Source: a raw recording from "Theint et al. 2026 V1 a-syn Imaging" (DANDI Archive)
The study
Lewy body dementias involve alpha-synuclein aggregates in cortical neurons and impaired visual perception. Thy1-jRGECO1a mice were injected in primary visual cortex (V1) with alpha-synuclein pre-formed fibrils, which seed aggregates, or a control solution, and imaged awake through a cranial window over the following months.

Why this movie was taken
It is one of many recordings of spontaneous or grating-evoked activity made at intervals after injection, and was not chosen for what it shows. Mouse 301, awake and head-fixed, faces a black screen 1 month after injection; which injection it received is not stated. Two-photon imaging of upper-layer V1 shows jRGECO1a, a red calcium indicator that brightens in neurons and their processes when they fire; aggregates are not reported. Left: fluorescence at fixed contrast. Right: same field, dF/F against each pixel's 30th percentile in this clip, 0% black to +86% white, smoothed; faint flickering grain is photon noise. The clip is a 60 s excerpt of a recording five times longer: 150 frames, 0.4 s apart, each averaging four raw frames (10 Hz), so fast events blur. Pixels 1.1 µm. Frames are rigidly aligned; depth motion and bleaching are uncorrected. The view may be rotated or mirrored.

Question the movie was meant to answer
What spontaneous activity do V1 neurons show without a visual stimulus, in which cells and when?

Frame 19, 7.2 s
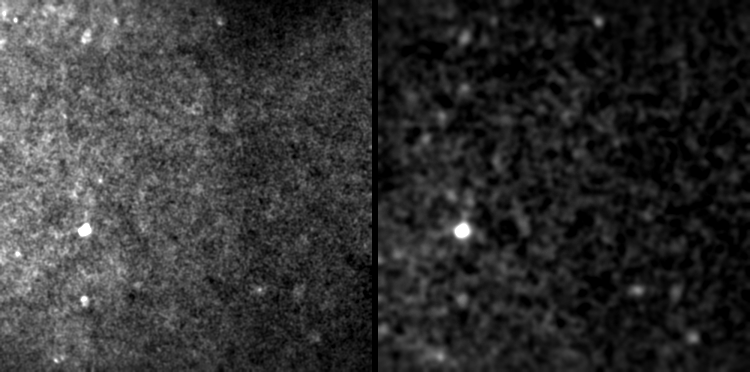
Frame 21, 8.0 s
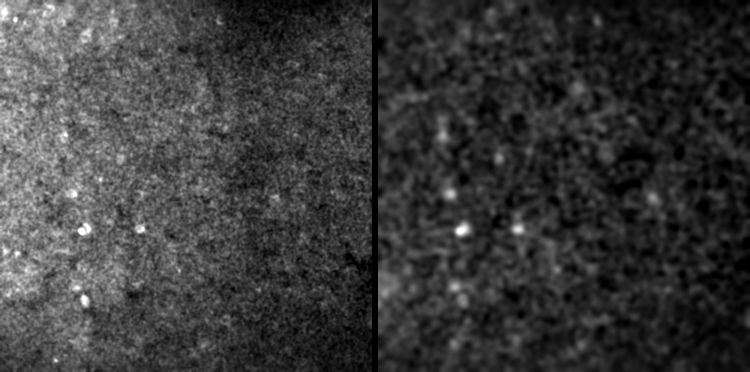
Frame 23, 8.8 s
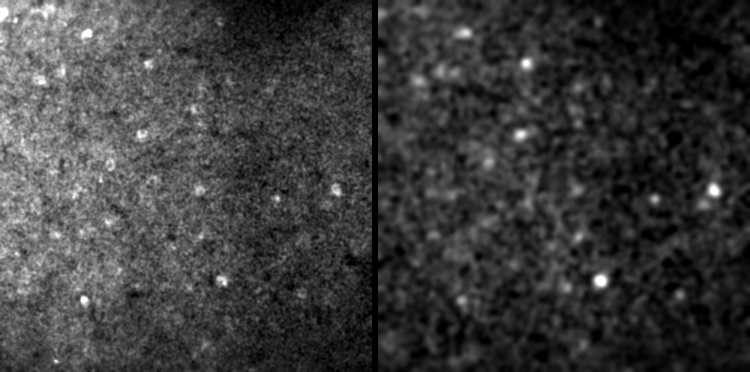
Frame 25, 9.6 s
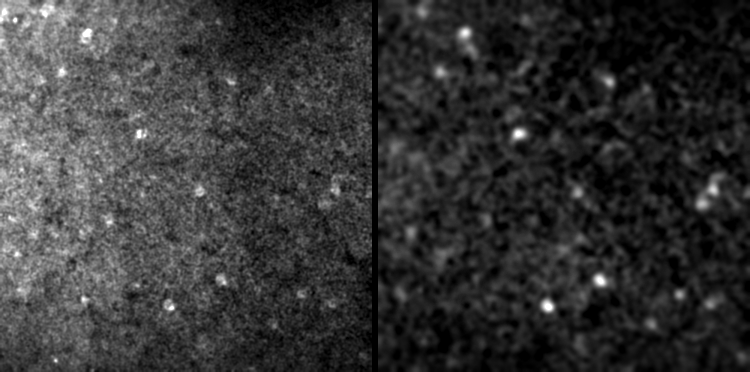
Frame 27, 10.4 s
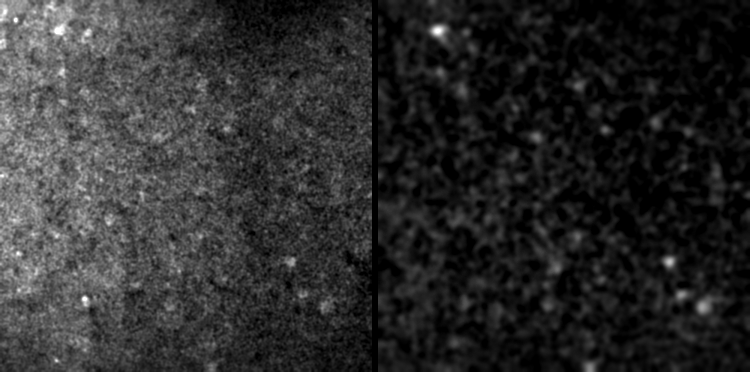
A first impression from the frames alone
One repeat-bursting neuron peaks about a second before three of the neuropil rises. Seen: the 6.4-8.0 s burster occupies the same position as a soma raised at 25.2-26.8 s and as the upper ring-shaped neuron of 34.0-35.6 s, an identity the notes did not link. Its strong phases come shortly before or alongside field-wide neuropil rises: the largest rise at 8.0 s, the jump at 26.8 s, and the recruitment at 36.8-37.2 s. Inference: it could be an early-recruited 'leader' cell, a cell driven by the same arousal change that later lifts the neuropil, or, least likely, a cell whose burst helps trigger the event. Three coincidences among many rises may be chance. Its weak rise at 13.6 s was followed by a drop, and the rises at 41.6, 48.4 and 50.8 s have no obvious preceding burst here.

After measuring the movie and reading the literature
One neuron bursts before three field-wide brightenings
In one minute of a mouse's resting visual cortex, one nerve cell fired three strong bursts, each peaking about half a second to just over a second before the whole field brightened, but only 3 of 10 such brightenings had one, and chance cannot be ruled out.

Resting visual cortex brightens and dims as a whole while individual neurons fire sparsely. The reader noticed one neuron firing strongly before three of these brightenings. The tests that would settle its meaning (the full five-minute 10 Hz recording, pupil or running traces, stimulating the cell) could not be run here.

What is seen: one neuron. The ring-shaped soma returns to the same few pixels in all three episodes with negligible lateral shift. Its bursts peak at 7.6, 25.6 and 35.6 s; the field steps up at 8.0, 26.8 and about 36.8 s, so 3 of 3 strong bursts come first, by 0.4, 1.2 and 1.2 s. The second burst has another peak in the step frame. Over the minute the cell best predicts the field 1.6-2.0 s later (r about 0.54), ranks first of 159 cells and exceeds best-cell nulls (p = 0.008; p = 0.0003).

What speaks against it: only 3 of 10 field rises follow a burst. Remove the first 12.8 s and the cell falls to sixth of 159, with a best-cell p of 0.39; after 40 s the coupling is gone. It was the only cell active before all three steps, but a third of random time triplets have such a cell. Of its five weaker peaks, one preceded a rise. In 0 of 5 other movies does a cell lead by 1.2-2.4 s beyond chance; shorter leads pass in 2 of 5 by one null and in none by the other.

The field signal is also not proven to be neuropil calcium. It changes by a nearly uniform fraction everywhere, and the average soma's correlation with it, 0.50, drops to 0.08 once a global gain is divided out. That division may remove real signal too, so depth motion, gain or scattered light stay open. The cell's lead over the field survives it.

If the cell drove the rises, nearby tissue might brighten first. The lag is the same at all distances, most rises occur without the cell, and published single-cell effects arise within about 0.13 s. Early recruitment by a shared slow change is my narrow preference (about 42%) over chance alignment (about 40%); this is inference.

Neurons leading slow population activity are already described by electrophysiology, nearest in Okun et al., with related cascades. What remains new is one unreplicated example. The source paper could not be opened.

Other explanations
(1) Chance alignment of a three-burst cell: about 40%, nearly equal. For: dependence on the first event (rank 6 of 159 and best-cell p = 0.39 without it), 33% of random triplets have a cell active before all three, no coupling after 40 s, 0 of 5 other movies. Against: whole-clip best-cell nulls p = 0.008 and 0.0003. 
(2) Field rise is depth motion, gain, blood volume or scattered light rather than neuropil calcium: about 14%. For: nearly uniform fractional change (ratio mostly 0.85-1.2), field correlation with the mean image falls as the field brightens (r = -0.42); the dark patch rises too; the correlation of other somata with the field, r = 0.50, falls to 0.08 when global gain is divided out, so it is no evidence for calcium, although this division also removes real shared signal. Against: lateral shift and speed r about 0. Static-punctum gain test inconclusive. It would still need the lead to be chance or movement-linked. 
(3) The burst helps trigger the rise: about 3%. For: order. Against: 7 of 10 rises without it, no distance gradient, published single-cell effects within 132 ms. 
(4) Surround-subtraction artefact: under 1%; raw soma agrees.

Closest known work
Nearest: PMC6458908 (opened in passages), Okun et al. 2019: mouse cortical neurons have reliable phases relative to slow population rate, some leading (16% lead, 10% lag at 0.1 Hz), and slow population rate follows pupil. Same: single neurons leading a population signal by seconds. Differs: electrophysiology, long recordings, spikes. Left as new: only an unreplicated example against field-wide calcium fluorescence. 
PMC12021030 (opened in passages), Yang et al. 2025: spiking cascades with early-firing neurons, phase-coupled to pupil in stationary mice; Allen Institute large-scale single-unit data, many cycles. 
PMC12894744 (opened in passages): holographic spikes in one V1 cell recruit about 15% of recorded neurons within 132 ms; causal, much faster. 
PMC5519560 (opened in passages): V1 neuropil coherent over 200 µm; no single-cell lead in passages read. 
PMC8853659 (opened in passages): human MEG power precedes pupil by 0.2-0.8 s. 
PMC11555060 (abstract opening only): single-neuron and network-burst interaction in culture.

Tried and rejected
Lateral motion: shifts at most 0.4 px, r about 0. Repeated frames: none. Saturation: 0.05% of pixels. Spread from the cell: no lag gradient. Static-punctum gain test: two chosen spots had almost no amplitude, others r 0.16-0.18; inconclusive. My earlier argument that soma-field correlation shows real activity: withdrawn after gain division. A check failed on a formatting error; redone as a check. 
Processing: the 60 s excerpt limits the count to three bursts and could by itself yield such an alignment. Four-frame averaging (0.4 s) makes the first lead a single frame and blurs order, but would not create 1.2 s. Rigid alignment leaves depth motion, which could produce field-wide brightening. Dimming and bleaching are uncorrected; detrending width does not change the result. Single imaging plane, not a projection.

